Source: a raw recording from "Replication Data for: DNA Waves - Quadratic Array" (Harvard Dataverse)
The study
Cell-free polymer physics. Solutions of purified, fluorescently stained DNA are driven by pressure through a microfluidic channel holding a square array of fixed micropillars, and filmed. DNA length, concentration, buffer and pressure vary between recordings. Nothing is alive or enzymatically active.

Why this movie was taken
It is one of a pressure series with phage lambda DNA (48.5 kbp), 100 ng/uL in 5x TE with beta-mercaptoethanol (inferred 3%). Nominal pressure here is 2000 mbar; when it was switched on or off is unknown. Single-panel widefield fluorescence, 10x, mid-array (inferred from the file name). Grey is DNA-bound dye (YOYO-1 per the paper); brightness roughly follows local DNA amount and illumination. Pillars (about 18 um pitch) and walls are dark. Scale is about 1.60 um/pixel (inferred). 225 consecutive raw frames, 21.0 ms apart, exposure 19 ms, cover 27.62 to 32.33 s of a 60 s recording. Contrast is fixed within this movie (gamma 0.8) and not comparable with others. Single molecules are not resolved, flow direction along the channel is not recorded, and fluid can pass several pillars between frames. The recording was not chosen for its content and may be uneventful.

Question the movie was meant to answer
How is the DNA fluorescence distributed among the pillars at this driving pressure, and does that distribution change in space or time?

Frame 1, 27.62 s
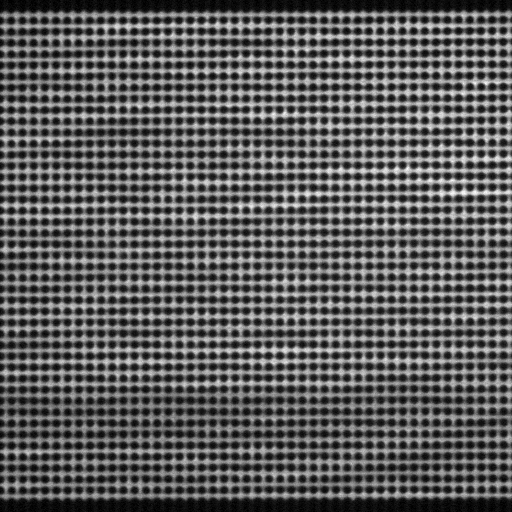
The system is a crowded solution of lambda DNA pushed through a square lattice of fixed posts. Each molecule is a flexible coil about a micrometre across at rest, with a contour near 16 µm, comparable to the pillar pitch. At 100 ng/µL the coils overlap, at about twice their overlap concentration of 50 µg/mL [PMC6465312], so the solution is viscoelastic: shear and extension between pillars stretch the chains, and they recoil more slowly than they pass from post to post. In other polymer flows, the stored tension can destabilise flow even without inertia and redistribute the polymer. The experiment asks whether strong driving, nominally 2000 mbar, does this here.

The DNA already fills the whole array but is unevenly distributed. Lanes parallel to the side walls are nearly continuous and brighter than the gaps between successive pillars within a row, which give about 0.7 of the lane signal. At 41 mbar the ratio is near 0.9, so strong flow, rather than unequal gap widths, makes most of this contrast. Low-DNA zones in these sheltered gaps are known from similar square arrays [PMC10893274]. On a larger scale, DNA-rich streaks run past many pillars, alternating with poorer bands, notably in the third nearest one side wall. Motion during the exposure probably lengthens the streaks. One frame cannot separate moving concentration differences from fixed uneven illumination, or prove flow.

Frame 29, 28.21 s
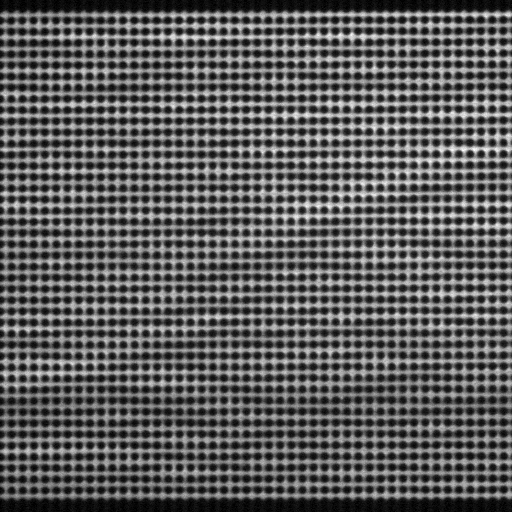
DNA is being swept through the array in fluctuating streaks: the lane-by-lane pattern loses nearly all resemblance to itself within about 0.06 s, while the posts stay put. Fixed illumination cannot make such streaks, and diffusion is too slow; a lambda coil would diffuse well under a micrometre in that time.

Flow direction and speed can be read along one side wall. At 27.64 s a bright streak enters that wall's lane at one end; at 27.66 s it spans about 30 pillars, beginning where it last ended, and at 27.68 s it is leaving at the other end. That is about 30 pillars per 21 ms step, near 25 mm/s. Its length is little more than the smear expected over the exposure, so it is probably a compact DNA-rich clump. Weaker ones follow between 27.73 and 27.87 s.

Richer patches step obliquely across several lanes near that wall at 27.87 s and in mid-array at 28.21 s, with opposite slants. This hints at coupling between lanes, probably from unsteady viscoelastic flow, though DNA entering unevenly upstream would also fit.

The lane-to-gap contrast and the poorer third beside the opposite wall persist on average. That third begins abruptly from one lane to the next and is absent at 3000 mbar, so much of it is probably DNA-poor lanes rather than illumination.

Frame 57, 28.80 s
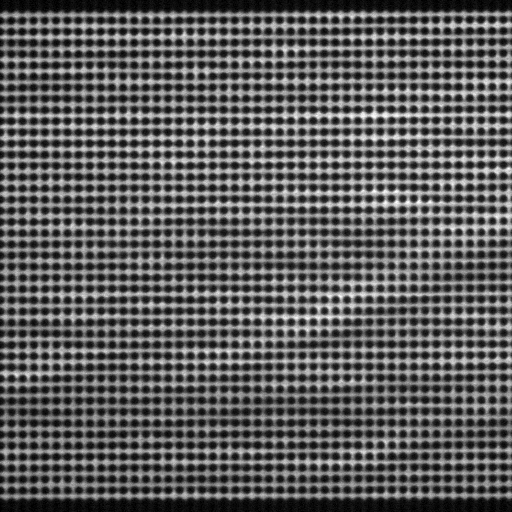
The flowing DNA gathers into a broad oblique band that crosses many lanes, stronger and better formed than the patch at 28.21 s. A small patch at 28.61 s grows into a DNA-rich diagonal by 28.69 s, with poorer solution beside it, and it can be followed frame by frame to 28.80 s, when it is shorter and weaker and about five pillars further along the lanes. It moves away from the entry end of the wall clumps, but at only about 1 mm/s, far slower than the 25 mm/s seen along the wall. The band is therefore probably a pattern through which DNA streams, provided these lanes flow anything like as fast as the wall lane.

Its tilt means lanes are enriched at staggered positions, and the gaps between pillars fill along it. Probably stretched chains make neighbouring lanes exchange solution or slow in sequence; uneven inflow sheared by lane-to-lane speed differences would look similar. A fainter diagonal with the same slant passes near the streaked wall around 28.50 to 28.55 s, but spacing does not repeat, so this is not a wave train.

A wall streak returns at 28.38 to 28.40 s, again shifting by more than 20 pillars between frames, so such clumps recur.

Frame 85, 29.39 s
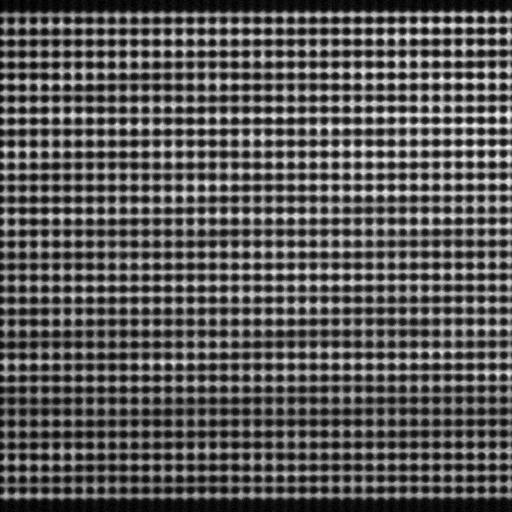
The DNA falls back from one organised band to weaker, scattered unevenness. The diagonal is barely recognisable by 28.90 s, with at most a faint patch further along, and no comparable band replaces it. Many short lane streaks keep changing. The half nearer the streaked wall stays somewhat richer; the additional brightening toward the exit end is the same at every driving pressure in the series, so it is optical. Organised enrichment therefore looks intermittent, perhaps because tension in stretched chains builds and relaxes irregularly, though uneven inflow remains possible.

At 28.90 s another bright streak enters along that wall, covering nearly half the visible length. One frame later it begins where it had ended and covers the remaining half, and then it is gone. A static strand would not do this; it is probably another compact clump smeared over the exposure, moving at 20 mm/s or more. DNA beside the wall thus moves some twenty times faster than the 28.69 s diagonal did, which supports reading that diagonal as a slow disturbance through which DNA flows. The lanes away from the wall could still be slower than the wall lane.

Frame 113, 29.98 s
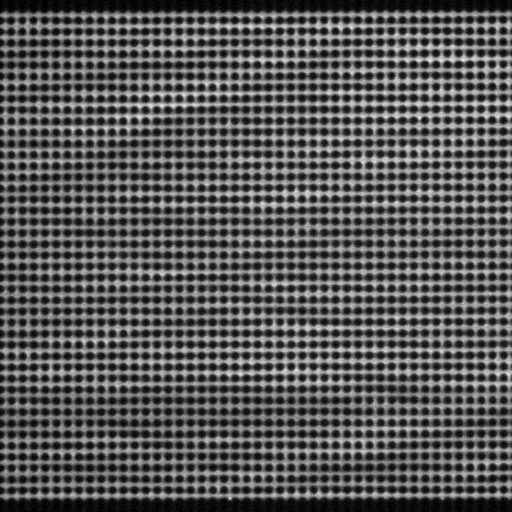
The flowing DNA stays weakly patchy, then begins to thin out across the array. The richer region beside the streaked wall holds its level to within about 2% until 29.91 s, then falls roughly 8% below normal by 29.98 s. The decline starts toward the entry end in the half with the wall streaks, and the other half has hardly changed. Solution poorer in DNA is therefore arriving, or chains are being held back upstream.

Meanwhile an enriched patch nearer the exit end steps obliquely across several lanes at 29.95 to 29.98 s beside the opposite wall, drifting at about 1 mm/s. Return of this staggered form fits intermittent viscoelastic exchange between lanes, although irregular upstream supply could do the same. No regular spacing emerges.

At that opposite wall, a compact bright spot holds its place and brightens steadily through the interval. An earlier spot at exactly this site brightened slowly too, and disappeared within two frames at about 29.13 s. DNA is probably snagging there, accumulating for several tenths of a second and then being shed; growth in place fits gathering DNA better than a single particle lodging by chance.

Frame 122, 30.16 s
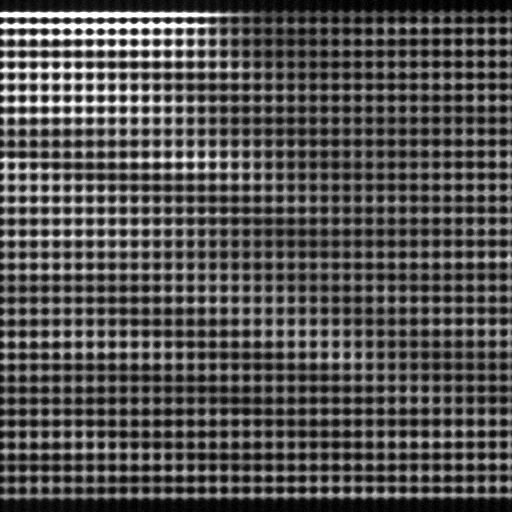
A strongly DNA-rich front sweeps into an array already depleted of DNA, the largest redistribution so far. From about 30.00 s the signal falls by some 13% over nearly the whole field, and in the wall lane ahead of the front it drops to little over half its usual level. The wall spot vanishes at 30.02 s. Within this depleted solution an oblique band near the first wall holds gaps about 1.2 to 1.3 times richer than usual between lanes about 15% poorer, so gaps can fill without richer solution arriving. That points to a local change of flow.

At 30.14 s the rich solution has just entered along the side wall that carried the earlier streaks. One frame later its wall tip has advanced 13 to 15 pillars, near 12 mm/s, downstream like the wall clumps but at about half their speed.

The brightest tip leads along the wall, while weaker gap-filled tongues deeper in the array already lie farther downstream, so the front is staggered rather than simply trailing. Paired depletion and enrichment fit a viscoelastic concentration wave, probably with tension making chains accumulate and release; a poorly mixed slug from upstream remains possible. One front cannot establish periodicity.

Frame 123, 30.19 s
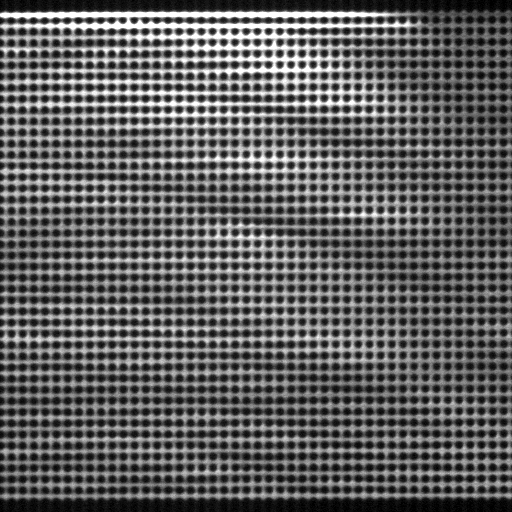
The DNA-rich front keeps its identity while sweeping onward, with the depleted zone still ahead of it. In this single 21 ms step its tip in the two lanes nearest the wall advances roughly 15 to 18 pillars, or about 13 to 15 mm/s, matching or slightly exceeding the previous step, although smear over the exposure blurs the edge. The opposite half changes much less.

The front now looks like part of a band with internal structure. Near its leading side, DNA fills the gaps between successive pillars as well as the lanes; toward the entry end, away from the wall, those gaps have dimmed and DNA lies mainly in lane streaks again. Gap filling therefore travels with the band, and is probably a brief change in local flow that carries chains into the sheltered spaces, then out again. A simple concentrated slug should brighten lanes and gaps together, so this favours a viscoelastic wave without proving it. The wall lanes stay rich well behind the tip.

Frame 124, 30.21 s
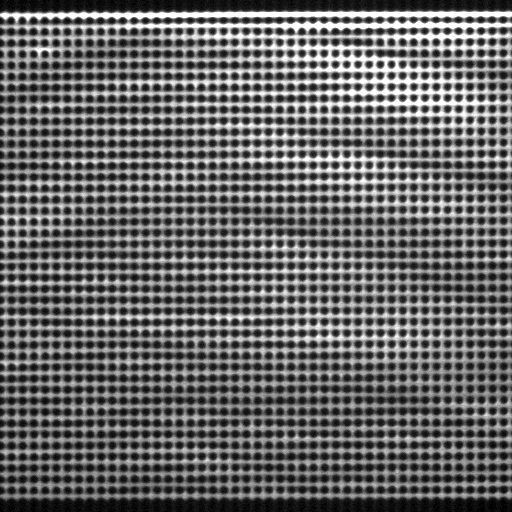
The DNA-rich band keeps travelling away from its entry end, and the depleted zone that led it has mostly been displaced from the field. The wall lanes are now enriched along the whole visible length. A few lanes in, the gap-filled core moves only about seven or eight pillars in this step, roughly 6 mm/s, so the 13 to 15 mm/s of the wall tip does not describe the band as a whole.

The core slants so that lanes farther from the wall are enriched farther downstream, and shorter diagonals deeper in the array share this slant. Such staggered, gap-filling enrichment fits tension coupling neighbouring lanes, probably with chains shifting briefly into sheltered spaces.

Behind the core, lanes near the wall have dimmed at the entry end, giving the band a trailing side, although the outermost lane stays rich. A finite, unevenly sheared slug remains possible.

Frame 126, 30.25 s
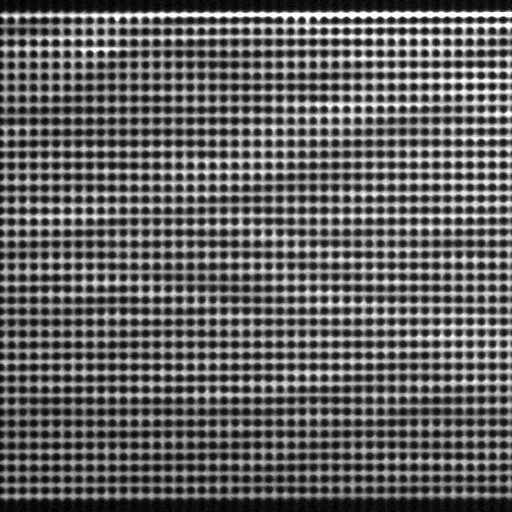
The DNA-rich band passes out of the downstream end, and the array returns to a weaker, more even mixture. At 30.23 s its gap-filled core has moved about another five to seven pillars, broadly matching the earlier 6 mm/s, and a poorer zone follows it near the entry end. By 30.25 s only a modestly enriched patch remains at the exit side, so the core has mostly left, though spreading may also weaken it. The wall lane stays rich but dims at the entry end, so its enrichment outlasts the core.

A short bright streak a few lanes from the wall stays in one lane, advancing about three pillars per step, or 2.5 mm/s. That is far slower than the clumps that ran along the wall at 20 to 25 mm/s, so this DNA probably drags on the posts or rides in slowed solution. At 30.25 s a bright fleck also appears beside a post of the row next to the wall, probably DNA snagged from the rich wall lane. Small staggered patches persist deeper in the array, but no second strong front follows yet.

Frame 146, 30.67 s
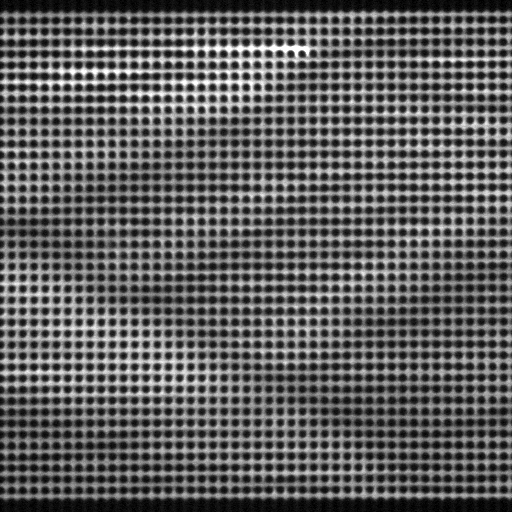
The array passes through a weak, patchy interval after the first band, then receives a second pair of DNA-rich bands about half a second later. The wall lane loses its enrichment, and faint diagonals drift through mid-array at 1 to 2 mm/s around 30.42 to 30.52 s. By 30.61 s richer solution shows at the entry end in both halves, and by 30.67 s two strong bands stand there, with depleted solution between them and ahead.

They tilt oppositely, each reaching farther downstream toward its nearer side wall. The band in the formerly quieter half fills gaps as well as lanes and advances roughly 13 pillars in 60 ms, near 4 mm/s, so strong redistribution is not confined to one wall. Round posts favour neither side, and other work with them found waves of both mirrored orientations, equally often [PMC10603618].

Stretched chains coupling lanes therefore explain either slant readily; uneven inflow remains possible. Two arrivals do not establish a period.

Near the first wall, a sharp streak a few lanes in appears to jump some 15 pillars between 30.63 and 30.65 s to the band's leading tip, then advances only about two pillars by 30.67 s. It is probably a DNA strand that caught up with the band and slowed sharply inside it.

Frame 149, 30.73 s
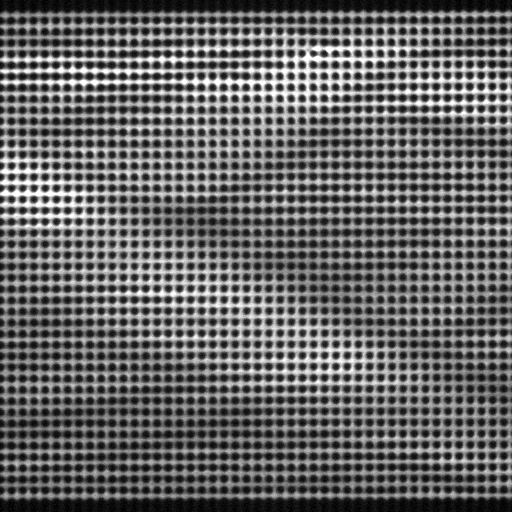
The two oppositely tilted DNA-rich bands keep travelling downstream, and the band in the formerly quieter half becomes a long diagonal front. Its leading tip advances about four or five pillars per step, near 4 mm/s, with depleted solution moving ahead of it. Strong enrichment also appears at the entry end near mid-channel by 30.71 s and intensifies. Much of this apparent spread across lanes could come from a tilted band sliding into view, so it need not mean DNA moves sideways.

Gap filling moves with the band: gaps between pillars dim behind it, near the entry end, leaving weaker lanes. The other band's core moves at roughly 2 mm/s and leaves rich lanes behind. Unequal speeds and different wakes suggest locally varying tension and resistance, probably from stretched chains, although an uneven inflow sheared by the flow still fits.

The sharp streak advances about three pillars per step, little faster than the core around it, and is much longer than that, so it is probably a DNA strand. By 30.73 s it has broken up, leaving a bright fleck around one post where its rear had lain, perhaps because it hooked there.

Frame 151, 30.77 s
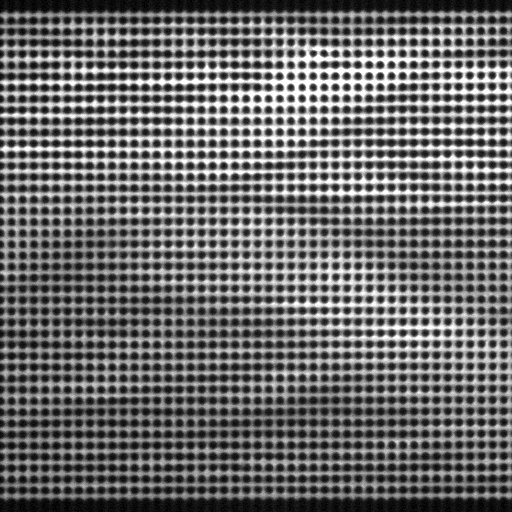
The DNA redistributes unequally across the channel: the half with the first front fills with rich lanes, while the other half carries its diagonal band downstream. The gap-filled patch that stood at the entry end near mid-channel is gone within one step, replaced by long lane streaks, and by 30.77 s rich lanes there reach the exit end. If that patch fed them, DNA raced along lanes at well over 10 mm/s, but new solution entering in the same step would look similar.

The diagonal band now moves about seven pillars per step, near 6 mm/s, so it has sped up. Its tip toward the wall weakens, and poorer solution now lies both ahead and behind. The other band's gap-filled core hardly advances but widens downstream. The bright fleck left by the broken strand holds at the same post, so it is probably DNA hooked there.

Slow, gap-filling cores beside fast lanes suggest locally raised resistance from tensed chains diverting flow, though uneven inflow still fits.

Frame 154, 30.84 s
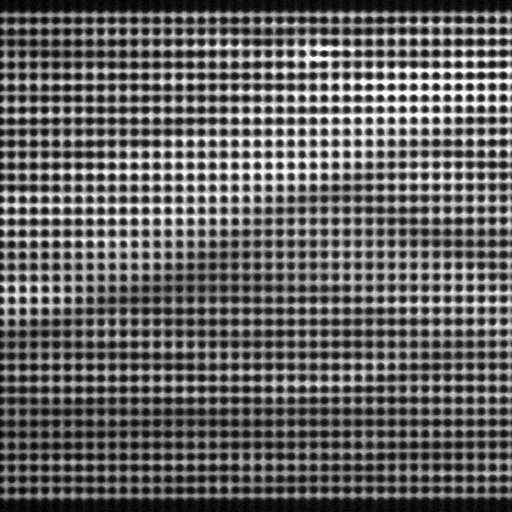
The DNA on the first-front side of the channel reorganises from lane streaks into one long oblique band that reaches past mid-channel. By 30.84 s it runs from the entry end, where a new gap-filled patch stands just beyond mid-channel, toward the exit near the first wall. Where lanes were bright and gaps dim, gaps brighten as lane streaks fade. That partial evening-out fits chains entering sheltered spaces as the local flow changes, although differently mixed solution arriving could look similar.

A depleted zone advances ahead of this band at roughly three to six pillars per step, about 3 to 5 mm/s, separating it from the opposite diagonal, which weakens and reaches the exit. The nearly stalled core moves on at about 3 mm/s, so the stall was temporary. Matching enriched and depleted motion supports a travelling tension-coupled wave, but not a fixed period.

The bright fleck still holds at its post while bands pass, and now looks drawn out around it, strengthening the case for caught DNA.

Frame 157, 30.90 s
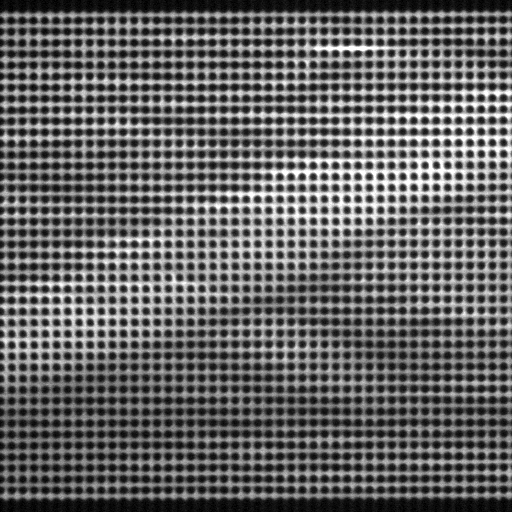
The oblique DNA-rich band travels downstream intact and becomes more sharply bounded at its rear. Its depleted leading zone advances roughly three or four pillars per step, near 3 mm/s. By 30.90 s DNA fills the gaps throughout the band, but just upstream the gaps are dark between thin lane streaks, with the boundary stepping from lane to lane. Gap filling thus appears and disappears with the band's passage, consistent with tension locally changing how solution enters sheltered spaces, though uneven inflow is not excluded. The band's shift toward the opposite side at any one post is probably a tilted structure sliding past, not DNA crossing the channel.

The caught DNA drapes around its post as two arms. The arm in one lane shortens while the other persists, and by 30.90 s a single straight streak, about seven pillars long, lies in one lane. It probably unhooked like a rope over a pulley. At over 100 µm it far exceeds one lambda molecule, so it is a multi-chain strand or clump, lengthened by exposure smear.

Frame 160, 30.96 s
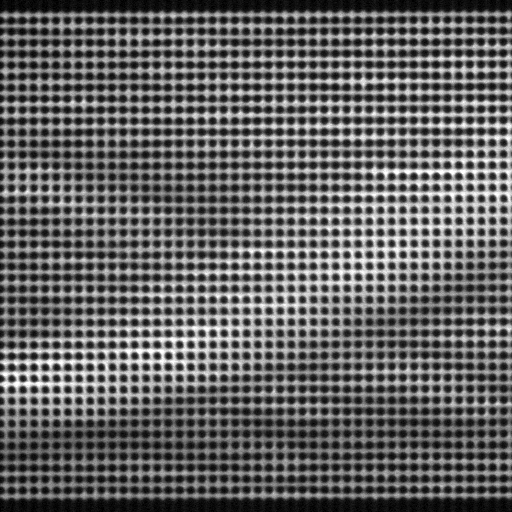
The oblique DNA-rich band keeps sliding downstream while its upstream end brightens beyond mid-channel, toward the formerly quieter side wall. Its stepped rear edge advances about 9 pillars in one lane and 13 in another over three steps, roughly 2.5 to 4 mm/s, and the depleted zone ahead keeps pace. Gaps are filled within the band and dim behind it, so this state still travels with it.

The strand freed from its post stretches into a streak of about 15 pillars reaching the exit by 30.92 s, and is gone by 30.94 s. Stretching or exposure smear could explain that length, but its front advanced at 9 mm/s or more, and clumps along the wall earlier ran at 20 to 25 mm/s. If such speeds reflect the fluid, DNA flows through the slower band, as cars pass through a traffic jam. Strand and clumps ran in or near the wall lanes, so this is not proof for the band's own lanes.

A poorer wake and then a small gap-filled patch follow at the entry end, perhaps the next band.

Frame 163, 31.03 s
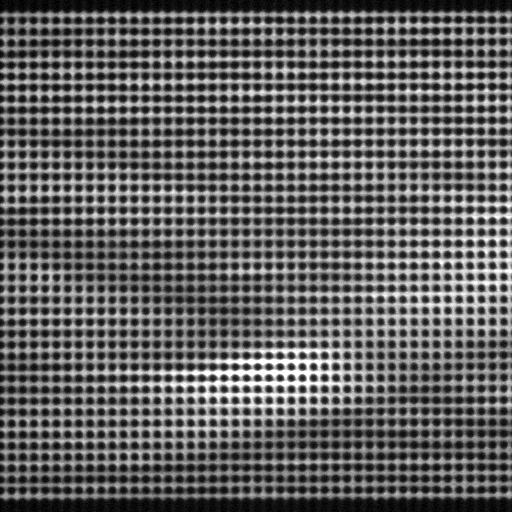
The DNA concentrates into a compact, intensely rich core as the long oblique band breaks up. The brightened upstream end seen at 30.96 s moves fully into the field and advances about five or six pillars per step, near 5 mm/s. By 31.03 s strong enrichment spans more lanes, while the stretch linking it to the exit portion has faded.

DNA fills the gaps toward the core's leading side, but thin lane streaks trail behind, with poorer solution beside them. These streaks may be faster lane flow piling chains into a slower, more resistive region, which would extend the traffic-jam idea. They could equally be DNA drawn out of its rear. Because the patch entered already rich, uneven inflow remains possible.

Nearer the formerly quieter wall, weaker gap filling follows farther upstream, preserving the band's slant. At the entry end near mid-channel, faint gap-filled patches now line up behind a poorer zone with the opposite tilt, farther downstream away from the first-front wall, perhaps the next band, though much weaker.

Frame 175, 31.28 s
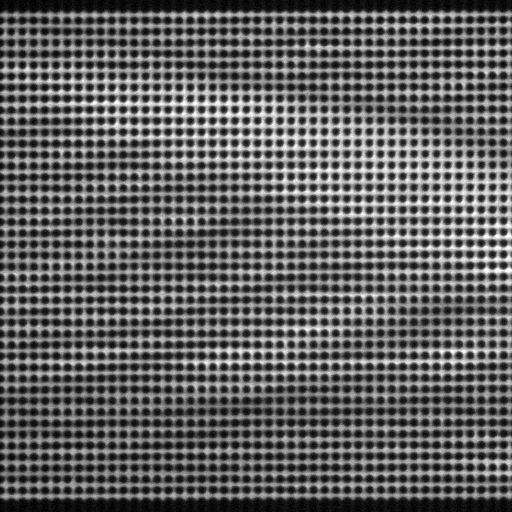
The DNA completes one redistribution and starts another with the opposite slant. The compact core stays concentrated as it leaves, its front advancing about 12 pillars between 31.03 and 31.07 s, again near 5 mm/s. Its portion nearer the formerly quieter wall reaches the exit later, and only a patch beside that wall remains by 31.15 to 31.19 s.

Meanwhile the weak enrichment at the entry end gives way to a broad band, clear by 31.19 s and stronger by 31.24 s. By 31.28 s it runs from the entry side near the first-front wall to the exit near mid-channel, sliding at roughly 2 mm/s at first and then about 3.5 mm/s. Gaps fill within it and dim behind, with depleted solution ahead.

A weaker patch in the other half slants the mirror way, so this pair points downstream at mid-channel, the reverse of the pair at 30.67 s. Switching slants at constant nominal pressure fit waves supported by tension in stretched chains, although fluctuating inflow could also supply them.

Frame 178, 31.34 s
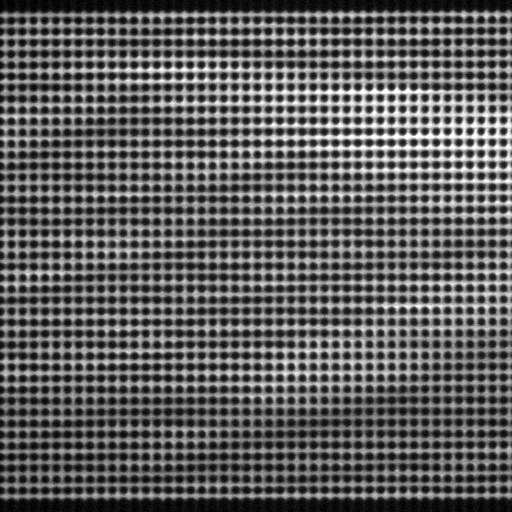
The tilted DNA-rich band gathers into a compact core as it nears the exit, while its weaker mirror partner lags. Nearer the first-front wall, the band advances about 13 pillars in three steps, near 3.7 mm/s, much as just before. Its exit end at mid-channel slides out of view, so its apparent retreat toward the wall need not mean DNA moved sideways.

By 31.34 s DNA fills the gaps in the core's forward part, but behind it bright lanes alternate with dim gaps. The compact core at 31.03 s had the same trailing streaks, so this structure recurs despite the opposite slant. That favours fast lanes feeding chains into a tensed, more resistive region, though DNA drawn out of the rear would look alike.

The mirror patch advances only about seven pillars, near 2 mm/s, while its gap filling broadens. Locally varying tension probably sets these unequal speeds; uneven inflow is not excluded. Only faint enrichment follows at the entry end.

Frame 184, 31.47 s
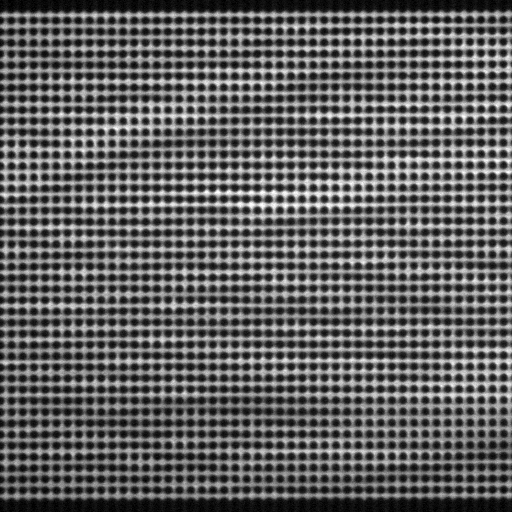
The array empties of its compact DNA-rich core and settles into weaker patches, another lull between strong bands. The core slides out at the exit end between 31.36 and 31.43 s, its portion nearer the first-front wall leaving last, as expected for a tilted band. Its mirror partner lags at roughly 1 to 2 mm/s and is still at the exit at 31.47 s, gap-filled and as enriched as it was at 31.34 s. The faster, richer disturbance therefore did not pull its neighbour along, so coupling across the channel seems weak or local.

Behind them, DNA gathers into two modest, gap-filled patches, one near the entry end and a brighter one near mid-array. Both reach farther downstream toward the first-front wall, opposite to the departing core, so the slant switches again. The entry patch advances only about a pillar per step, near 1 mm/s, while the mid-array patch brightens between 31.45 and 31.47 s with little clear displacement. That could be stretched chains accumulating locally where resistance rises, but fast lanes delivering richer solution within one step would look the same.

